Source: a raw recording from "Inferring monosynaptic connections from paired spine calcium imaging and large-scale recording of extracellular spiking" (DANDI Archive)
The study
Neurons from embryonic Wistar rat cortex are cultured on high-density microelectrode arrays of 26,400 electrodes. Calcium in dendrites and spines is imaged while about 1,000 electrodes record spiking across the network. The study asks whether the neuron driving a given spine can be identified by matching the spine's calcium signal to the recorded spike trains.

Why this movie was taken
It is one of many paired recordings, not chosen for what it shows and possibly uneventful. Culture 2763, spontaneous activity; no stimulus or drug is recorded. One grey panel shows the whole field: spinning-disk confocal, one plane, with an unnamed fluorescent calcium indicator (brighter when calcium rises). Any faint regular grid is the chip's electrodes. Acquired at 9.8 frames/s; three raw frames are averaged per movie frame (about 0.31 s apart), so faster changes are blurred. Pixels are binned 2x2, which limits spine detail. 180 frames, 0 to 54.92 s, an excerpt (raw frames 441-980 of 1200). Fixed contrast, gamma 0.6; no motion or bleaching correction; scale not recorded; possibly rotated or mirrored. Simultaneously recorded network firing (66 units, not necessarily the cells in view) peaked at 1.0, 5.9, 9.7, 12.1, 14.8, 17.7, 19.1, 20.6, 24.4, 26.1, 32.0, 32.7, 36.5, 37.7, 43.0, 47.2, 50.2, 51.6 and 54.5 s; these are measurements, not stimuli.

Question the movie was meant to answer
Does calcium-indicator brightness change in the cell bodies, dendrites or spines in view during spontaneous activity, where and when, and does any change relate to the recorded network firing?

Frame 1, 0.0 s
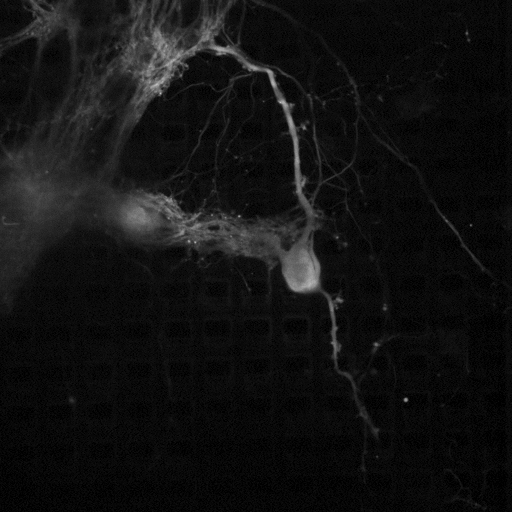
Cultured rat cortical neurons have wired themselves into a spontaneously active network on an electrode array. One neuron lies in sharp focus: its soma sends a thick dendrite toward a dense mat of neurites and a thinner one the opposite way, both carrying short side protrusions that are probably spines, the usual sites of excitatory input. A neurite bundle links it to a second soma, blurred because it sits out of the confocal plane, at the edge of a cell cluster. Thin, sparsely branched processes crossing the open ground may be axons, though shape alone cannot settle that.

In such neurons, glutamate at a spine admits calcium locally, mainly through NMDA receptors, whereas action potentials open voltage-gated channels and raise calcium across the soma and dendrites. The experiment asks whether those signals follow recorded spikes, so a lone spine brightening would suggest synaptic input, and a cell-wide rise would suggest firing.

The indicator fills the soma and thick dendrite fairly evenly, with a slightly dimmer soma interior, perhaps the nucleus. Brightness here also reflects indicator load and thickness, so one frame cannot show whether calcium is at rest. The first network peak comes at 1.0 s.

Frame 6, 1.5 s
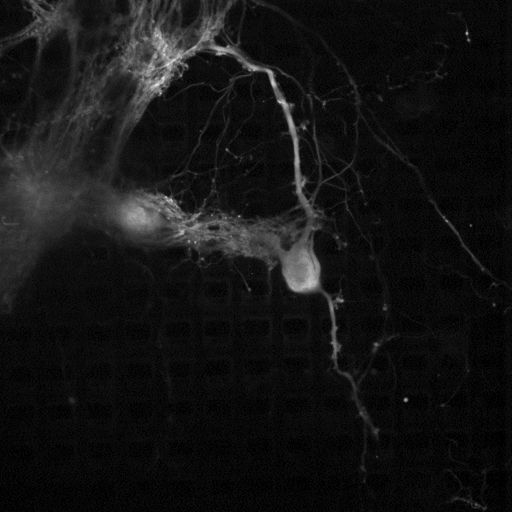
The network fires a burst, and calcium rises almost together across many processes in view. Neurites are near rest through 0.6 s, brighten by 0.9 s, are brightest at 1.2 s and are already fading at 1.5 s, bracketing the recorded firing peak at 1.0 s. The bright speck on the open ground stays steady, which argues against a lamp change.

The dense mat, the bundle beside the blurred soma and thin beaded processes gain most, roughly doubling or more; some of these fine branches were barely detectable before and remain above their starting level at 1.5 s. Spikes invading them probably opened voltage-gated calcium channels, and thin processes with much membrane per volume change concentration quickly. Their beads suggest presynaptic varicosities, strengthening the axon reading.

The focused neuron's two dendrites gain about 65%, its soma about 50%. That fits cell-wide calcium entry, perhaps from a few spikes, but strong synaptic drive could contribute. Two protrusions on the thinner dendrite, a knob near the soma and one farther out, gain about three times as much as the shaft beside them. Local synaptic entry into spines could explain this, but so could active axonal varicosities pressed against them.

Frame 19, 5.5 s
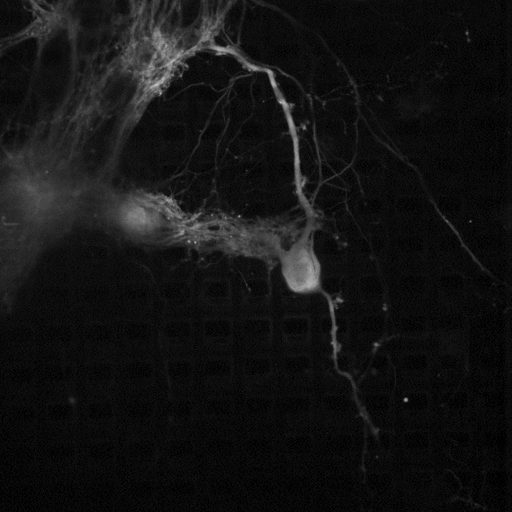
The neurites clear the calcium from the 1.0 s burst, and then a subset of processes becomes active without the rest of the network. Between 1.5 and about 2.8 s the fine processes on the open ground fade toward their earlier level. Pumps and exchangers are probably extruding calcium, although the indicator's own unbinding also sets this pace.

At 4.0 s strands in the neurite mat leading toward the cell cluster, neurites in the bundle and a patch inside the cluster flare together, gaining about 40 to 75%. None was raised at 3.7 s. The neurites are already fading at 4.3 s and have lost most of their gain by 4.6 to 4.9 s, whereas the cluster patch peaks at 4.3 s. No listed network peak falls here. One cell or a few probably fired, with branches running through both bundles.

The focused neuron's soma and shafts gain only a few per cent, so it probably did not fire. Yet one site with a side protrusion partway along its thinner dendrite brightens by about 30% at 4.0 and 4.3 s while the adjoining shaft stays flat. That is what synaptic input to a spine would look like, but an active axon crossing there would look the same at this resolution. By 5.5 s calcium is near rest, just before the 5.9 s peak.

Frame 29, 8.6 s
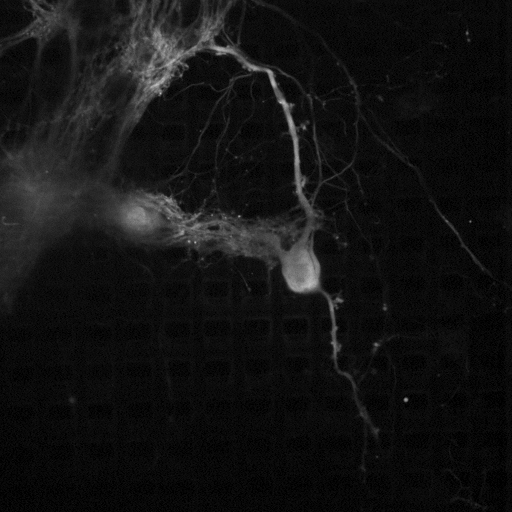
The network bursts again, and this time the focused neuron clearly takes part. The rise begins at 5.8 s, when both its dendrites have gained about 75% and its soma about 40%, and by 6.1 s, just after the 5.9 s firing peak, all three are roughly three times their resting level. That cell-wide rise, far larger than during the first burst, probably reflects several action potentials opening voltage-gated channels, with synaptic input adding to it. Dendrites leading the soma fits their greater membrane area per volume, although synaptic input arriving first would give the same order. Its spines brighten with the shaft, so a local synaptic signal cannot be separated out.

The neurite mat, bundle, blurred soma and fine open-ground processes rise too, which points to shared network drive. Thin neurites lose about three quarters of their gain by 6.4 s, then fall more slowly, as expected from buffering and extrusion, while the focused soma still holds about a third at 6.7 s. A short beaded branch between the two bundles fades only slightly later than the other neurites.

The soma's centre gains less than its rim at 5.8 and 6.1 s and catches up by about 6.7 s, possibly because calcium takes time to spread inward to the nucleus. By 8.6 s most processes are near rest.

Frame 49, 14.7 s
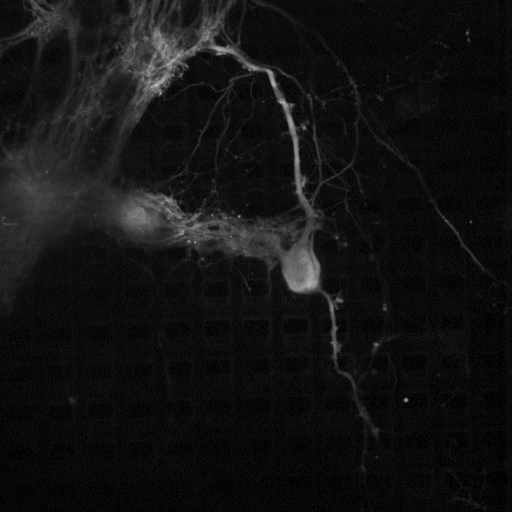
The focused neuron and its neighbours finish clearing calcium from the 5.9 s burst, and no new cell-wide rise occurs. Both somata dim smoothly to rest by about 11 s, later than the dendrites. Large cell bodies have little membrane per volume, so they probably extrude calcium slowly, and nuclear calcium may drain later still.

The network peaked at 9.7 and 12.1 s, yet the focused soma and thick dendrite only decay or stay flat, within about 1%, from 9.5 to 10.7 s and from 12.0 to 12.6 s. These peaks, among the stronger ones so far, therefore probably recruited these cells weakly or came mainly from neurons elsewhere. Network firing does not guarantee a calcium rise here.

One brief event does appear. At 11.7 s a few thin fibres in the mat and the bundle flicker, with one bead beside the far bend of the thick dendrite gaining about 50% and the surrounding neurites only 5 to 10%; all are back at rest by 12.0 s. Some of them also flared at 4.0 s, so a single axon may have fired once or twice. The flicker precedes the 12.1 s peak by about 0.4 s, so it does not match it. The 14.7 s state comes just before the 14.8 s peak and cannot yet show a response.

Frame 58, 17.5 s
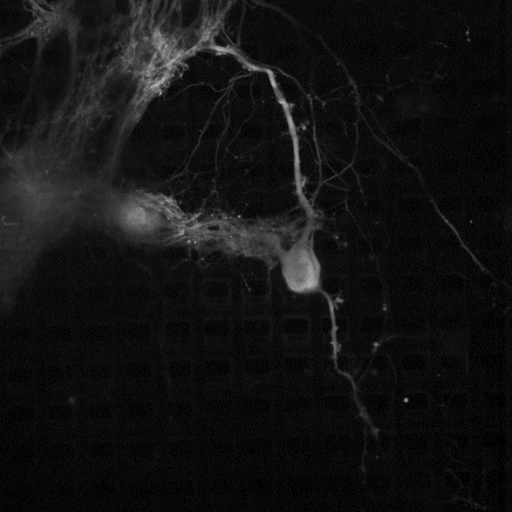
The network peak at 14.8 s is followed by a partial response: cells at the edge of the cluster load calcium while the focused neuron largely stays out. At 15.0 s the blurred soma, the neurites beside it and the bundle have nearly doubled, and the cluster and the strand running from the mat toward it have gained 60 to 70%. The focused soma and both its shafts gain only about 10%, so this neuron probably fired at most once or twice, and light from active neighbours may account for some of the gain.

Two sites with side protrusions on its thinner dendrite do better, gaining about 45% while the shaft between them gains 11%. One of them also brightened at 4.0 s. These may be spines receiving input from the active fibres, or varicosities of those fibres lying on the dendrite.

The blurred soma's rise makes action potentials in that cell likely. The strand, the bundle neurites and a bead beside the thick dendrite were also active at 4.0 s, so some of the same cells are probably involved.

The mat and bundle lose most of their gain by 15.3 s and the neurites beside the soma by 15.6 to 16.0 s, whereas the soma dims more gradually, consistent with slower clearance from a large cell body. By 17.5 s calcium is near rest, just before the 17.7 s peak.

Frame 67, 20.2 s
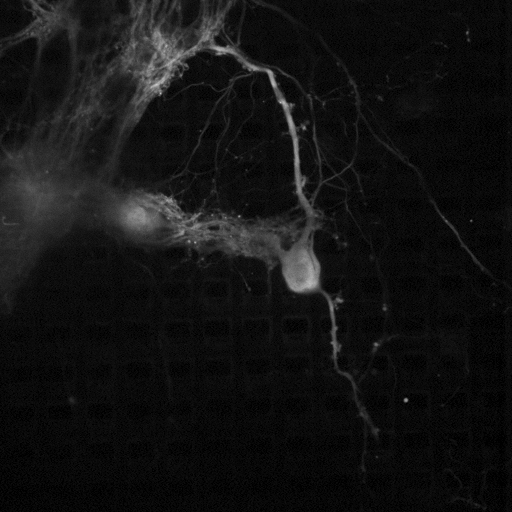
The network fires a shared burst, followed about a second later by a smaller event confined to a subset of processes. At 17.8 s, just after the 17.7 s peak, calcium is high in the focused soma, both its dendrites, the mat, the bundle, the blurred soma and many fine processes. This neuron, nearly silent at 14.8 s, therefore joins again, probably with several spikes opening voltage-gated channels throughout the cell. Its soma centre gains less than the rim at 17.8 s and catches up by 18.4 s, suggesting calcium spreads inward. Its spines brighten with the shaft, so local synaptic entry cannot be isolated during the burst. Most of the gain in thin processes is lost by 18.4 s.

At 19.0 to 19.3 s, around the 19.1 s peak, the mat strand leading toward the cluster and neurites beside the blurred soma brighten again, while the focused neuron's soma and shafts show at most a slight pause in their decline. The protrusion site partway along its thinner dendrite rises again with the fibres, to nearly 40% above rest, and holds there at 19.3 s as the adjoining shaft falls to 9%. This resembles the 4.0 and 15.0 s events, strengthening the idea of a recurring group, perhaps branches of the same cells, that contacts this dendrite. These neurites fade by 19.9 s, and calcium is near rest at 20.2 s, before the 20.6 s peak.

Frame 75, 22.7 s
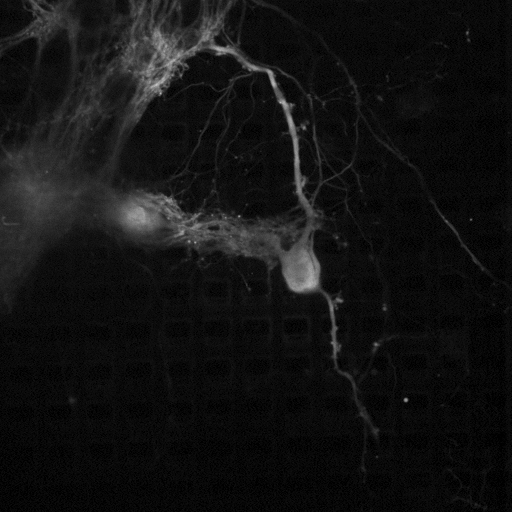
The 20.6 s network peak recruits the cluster-edge cells strongly and the focused neuron modestly. Calcium starts to rise in all of them at 20.6 s and peaks together at 20.9 s: the blurred soma reaches about 3.4 times its resting level, its largest rise so far, while the mat, the bundle, the neurites beside that soma and the cluster gain about 105 to 145%.

The focused neuron joins weakly. Its two dendrites rise from near rest to almost 60% above it and its soma to nearly 50%, about a quarter of its gain in the large bursts. The thinner dendrite runs across open ground away from the active bundle, so scattered light cannot explain this; a few action potentials probably invaded the cell, or strong synaptic drive depolarised it. Its knob near the soma gains more than twice as much as the shaft, which again fits either local synaptic entry or an axonal varicosity resting there.

By 21.2 s the neurites have lost most of their gain, whereas the blurred soma still holds about 60% of its own and remains raised at 22.7 s. Both peaked in the same frame, so the difference reflects slower clearance from a large cell body, not later entry. The focused neuron's partial rise shows that its participation is graded.

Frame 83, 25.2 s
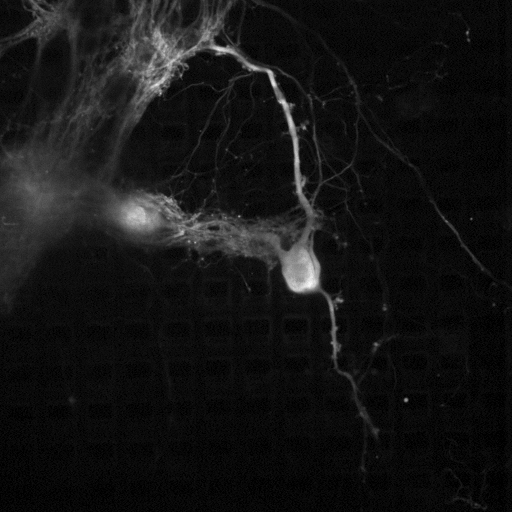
The network peak at 24.4 s recruits the focused neuron and the cluster-edge cells together, as at 5.9 and 17.7 s. Beforehand, the blurred soma finishes its slow clearance, and calcium is only just starting to climb at 24.2 s. At 24.5 s the focused soma and both its dendrites are at three to four times their resting level, along with the mat, the bundle, the blurred soma and the cluster; the fine open-ground processes gain as much as in earlier shared bursts. Several action potentials probably opened voltage-gated channels throughout the focused neuron. Its spines rise with the shaft, so no local synaptic signal stands out.

At 24.5 s the focused soma's rim gains more than its centre; by 25.2 s the centre has caught up, which supports the idea that calcium enters near the membrane first and reaches the interior, perhaps the nucleus, later. The mat and bundle have lost about 70% of their gain by 24.9 s and the thinner dendrite a little more. The thick dendrite has lost about half by then and most by 25.2 s. Both somata still hold nearly 40% at 25.2 s, consistent with slower clearance from cell bodies.

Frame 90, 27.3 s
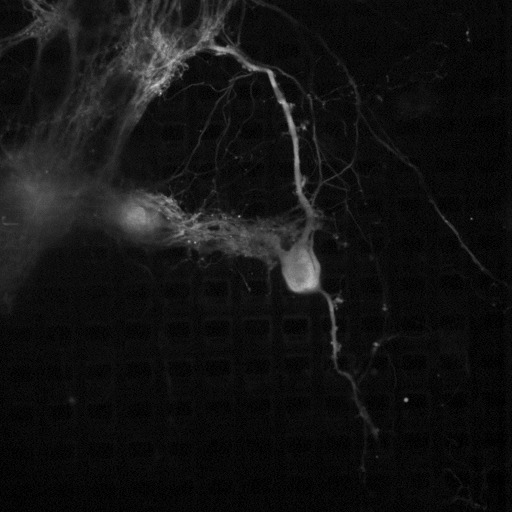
The recurring subgroup fires again about 1.7 s after the shared burst, and the focused neuron fires with it. That neuron's soma and dendrites dim through 25.8 s, when the dendrites are about 20% and the soma 37% above rest. At 26.1 s, on the recorded network peak, both dendrites jump to about 65% and the soma to 64%. The whole cell is outlined by this gain, so a few action potentials probably invaded it. Its spines rise with the shaft.

The mat strand leading toward the cluster, a patch inside the cluster and neurites in the bundle flare at the same time, but they outlast it: the strand and the cluster patch are brightest at 26.4 s, when the focused dendrites have already halved. The fibres therefore probably kept firing after the focused neuron stopped. Most of the strand's gain is gone by 26.7 s, consistent with rapid clearance from thin processes.

The blurred soma only pauses in its decline, which overlapping neurites could explain. The active fibres therefore probably belong, at least partly, to another cell, perhaps one in the cluster, and this soma joins only some events. By 27.3 s most processes are near rest. A burst 1.7 s earlier evidently does not prevent the focused neuron from firing again.

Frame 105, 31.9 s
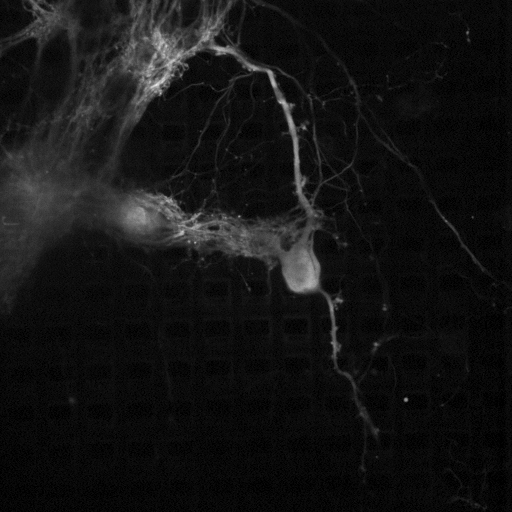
The network goes through the longest gap between its listed firing peaks, and the cells use it to return to rest. Between 27.3 and about 29.5 s the blurred soma, the hazy cluster and the focused soma finish clearing calcium, while the thick dendrite, spines and fine processes, already nearly empty, hold steady. Slow extrusion from the cell bodies probably explains this. No neurite flare like that at 4.0 s occurs in any frame through 31.6 s, so the subgroup too is silent while the network is.

At 31.9 s, calcium starts to rise in the neurite mat, its strand toward the cluster, the bundle and the cluster, all gaining about 30%, and slightly less in the blurred soma. This coincides with the 32.0 s network peak, so spikes are probably just reaching these processes. The focused neuron's dendrites gain only 10 to 15% and its soma about 6%; whether it joins fully remains open.

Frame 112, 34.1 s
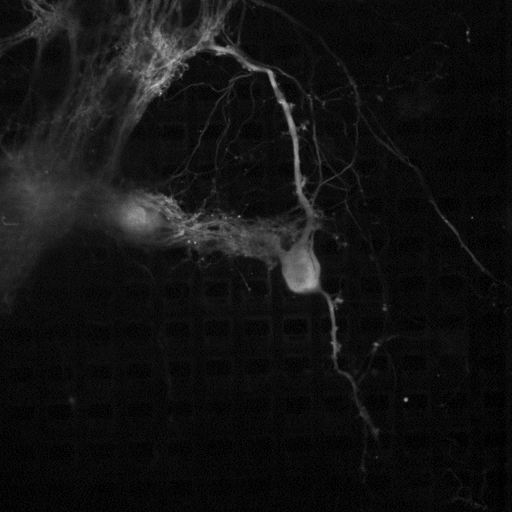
The burst that began at 31.9 s grows into a strong response of the cluster-edge cells and many fine processes, but the focused neuron largely stays out. At 32.2 s the blurred soma is three times its resting level, the mat, its strand, the bundle and the cluster have more than doubled, and beaded open-ground processes are bright. The focused soma and dendrites gain only about 15 to 25%, so this neuron probably fired few or no spikes. If the beaded processes are axons, activity can spread widely among them without driving this cell strongly, perhaps because few contact it or inhibition holds it back.

A second wave follows at 32.8 s, matching the 32.7 s peak. The short beaded branch between the bundles, the distal arbor and other thin processes fade at 32.5 s, then nearly double again, while the focused neuron, the blurred soma and the bundle keep falling. Two protrusions on the focused neuron's thinner dendrite, including the knob near its soma, reach about 105 to 150% above rest with the shaft at 5%. A thin process reaching the knob lights up with it, so these are probably axonal varicosities touching the dendrite, although input to spines there is possible.

The thin processes fade by 33.4 s, whereas the blurred soma clears through 34.1 s.

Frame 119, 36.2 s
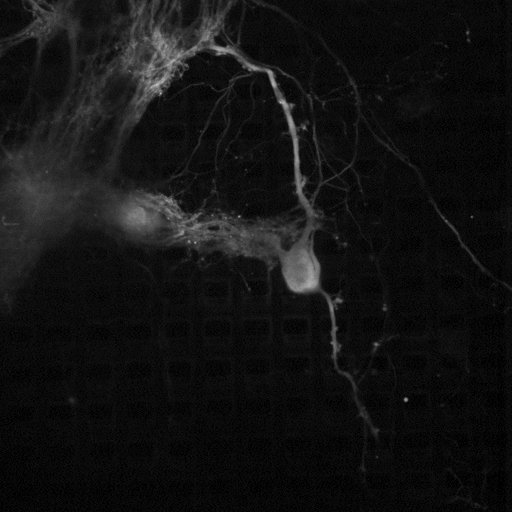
The network is between listed firing peaks, and the cells finish clearing calcium from the 32.0 and 32.7 s bursts. The blurred soma loses its last 15 to 20% between 34.1 and about 35.6 s, with no new rise, and the hazy cluster loses a few per cent. The soma's rounded centre remains its brightest part, as expected if a large cell body, and perhaps its nucleus, extrudes calcium slowly; overlying thickness could contribute.

The thin open-ground processes are already at rest by 34.1 s and do not fade further, so even after two waves of activity fine neurites empty within about 1.5 s, well before the cell body.

The focused neuron's soma, dendrites and the protrusions on its thinner dendrite hold steady, so neither firing nor a strong local synaptic input is evident. No subgroup flare occurs in any frame. Calcium is near rest just before the 36.5 s peak.

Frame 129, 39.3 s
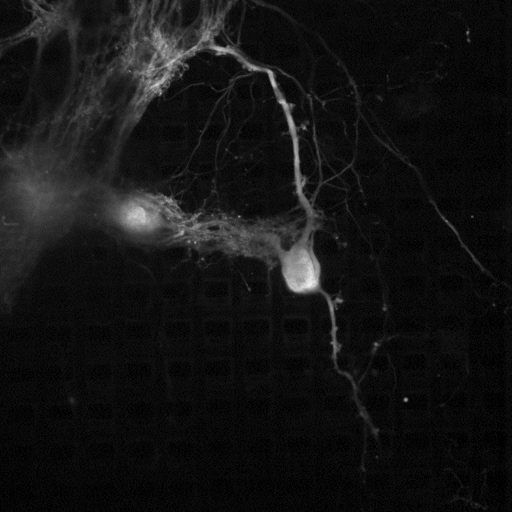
The network fires two shared bursts about 1.2 s apart, and the focused neuron joins both. On the 36.5 s peak its dendrites are already three to three and a half times their resting level, its soma about double, along with the mat, the bundle and the blurred soma; the soma climbs a little further at 36.8 s while the dendrites hold or fall. Calcium drops by 37.4 s, then climbs again at 37.7 s, on the next peak. The dendrites hold near that level into 38.0 s, when both somata reach their highest levels so far. The second burst thus adds calcium before the first load is cleared, and firing probably lasted longer this time.

A preceding burst therefore does not silence this neuron: its response to the second peak is at least as large as to the first, unlike the weaker follow-up at 26.1 s.

The focused soma's centre gains less than its rim at 36.5 s, but by 38.4 s it has filled in further than at rest and stays so through 39.3 s, supporting delayed and lingering calcium in the interior, perhaps the nucleus. By 39.3 s the thin neurites and thick dendrite are about 20% above rest or less, whereas the somata remain raised by 75 to 100%, as slower clearance predicts. The spines follow the shaft, so no isolated synaptic signal stands out.

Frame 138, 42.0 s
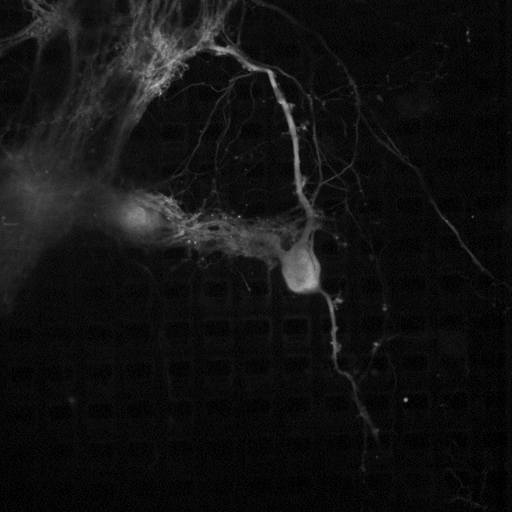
The two somata clear the calcium left by the paired bursts at 36.5 and 37.7 s, and nothing reloads them during this pause between listed network peaks. Both dim steadily, from about 75 to 100% above rest at 39.3 s to within a few per cent of it at 42.0 s, most obviously in the blurred soma's rounded centre and the interior of the focused soma. The thick dendrite and its spines lose much less, having already shed most of their load. That difference argues against bleaching as the main cause and favours slow extrusion from large cell bodies, with calcium perhaps also draining from the nuclei.

The fine open-ground processes, including the distal arbor and the short beaded branch between the bundles, carry only a small residue at 39.3 s and are at rest by about 40 s. Cell bodies thus take some two seconds longer than thin processes to empty after the same bursts.

No neurite flare or lone protrusion response occurs in any frame. Calcium is near rest about a second before the 43.0 s peak.

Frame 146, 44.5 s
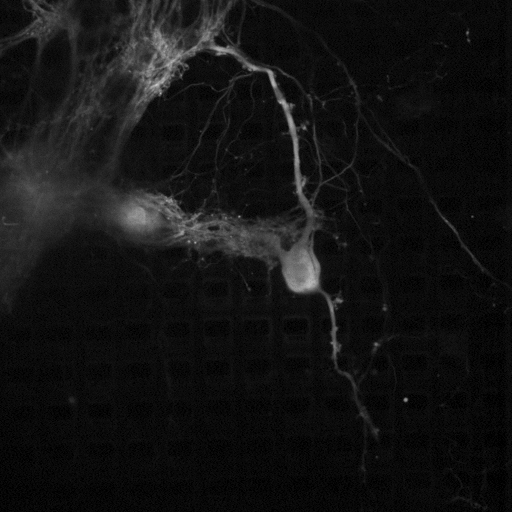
The network fires another shared burst that recruits the focused neuron, and this time the rise itself is caught. At 43.0 s, on the recorded peak, calcium is already climbing in the mat, the neurites beside the blurred soma and the focused neuron's dendrites, which have gained about 65 to 90%, while its soma has gained 38%. By 43.3 s both of its dendrites, its soma, the bundle, the blurred soma and many fine open-ground processes are bright. Its rise, about 100% in the soma and 130 to 150% in the dendrites, is only a little over half of that in the bursts at 24.4 and 37.7 s, so it probably fired fewer spikes.

Action potentials probably opened voltage-gated channels throughout the cell, with the dendrite's greater membrane per volume raising its calcium sooner than the soma's. Dendritic synaptic input arriving before firing would give the same order, and these frames cannot separate them. The spines rise with the shaft.

The neurites lose most of their gain by 43.6 s, while the blurred soma's centre clears more slowly and remains slightly raised at 44.5 s. No second event follows by then, unlike after the 36.5 s burst.

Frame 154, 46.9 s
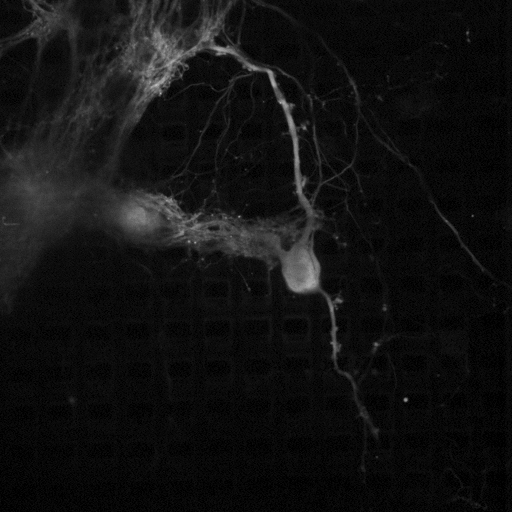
The cells finish clearing calcium from the 43.0 s burst, and the network stays between listed firing peaks. From 44.5 to about 46 s the blurred soma's rounded centre dims steadily and the focused soma loses its last 10 to 15%, while the thick dendrite and its spines, already nearly empty, lose only a few per cent. The fine processes are at rest by about 45 s. This repeats the order seen after earlier bursts, with thin shafts emptying first and cell bodies, perhaps with their nuclei, draining over a few seconds.

No clear subgroup flare follows this shared burst, whereas one came 1 to 2 s after those at 17.7 and 24.4 s. The follow-up is therefore not obligatory, perhaps because recovery of excitability or transmitter supply varies from burst to burst. A single faint flicker does pass through several thin open-ground processes and fibres in the mat at 46.3 s, about a tenth of their burst response, perhaps one spike in a few axons; the focused neuron does not follow. Calcium is near rest just before the 47.2 s peak.

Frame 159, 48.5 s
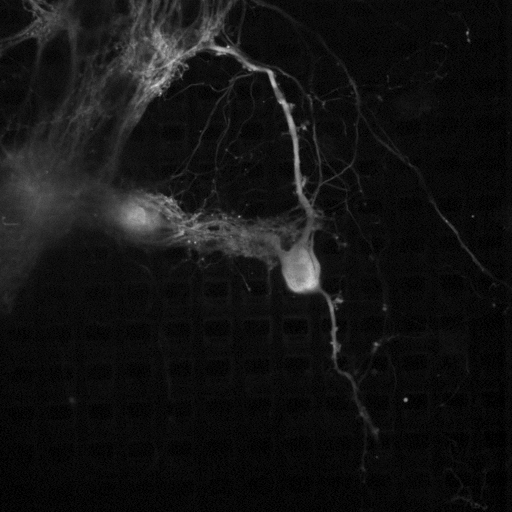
The network fires a strong shared burst, and the focused neuron joins it. At 47.2 s, on the recorded peak, calcium is already high in its soma and both dendrites, the mat, the bundle, the blurred soma and many fine processes, including the far distal arbor. Near-simultaneous loading of the whole neuron again fits action potentials opening voltage-gated channels, and the spines rise with the shaft. The soma's centre lags its rim, as in earlier large bursts.

By 47.6 s the mat, the bundle and the thinner dendrite have lost about half their gain or more, whereas the thick dendrite keeps about 70% and both somata more than 80%. A smaller membrane area per volume probably slows clearance in these thicker compartments, although the brightest dendrite exceeds the display range at the peak, so its true loss is larger. The distal arbor and the short beaded branch between the bundles also keep three quarters or more, probably because spikes continued in those axons. By 48.5 s the dendrites and fine processes are within about 20% of rest, except for the very dim arbor, while the somata remain 40 to 50% above it.

This neuron's large responses have mostly followed pauses of about 3 s or more, suggesting recovery matters, but its weak response at 32.0 s and its strong one at 37.7 s break that rule.

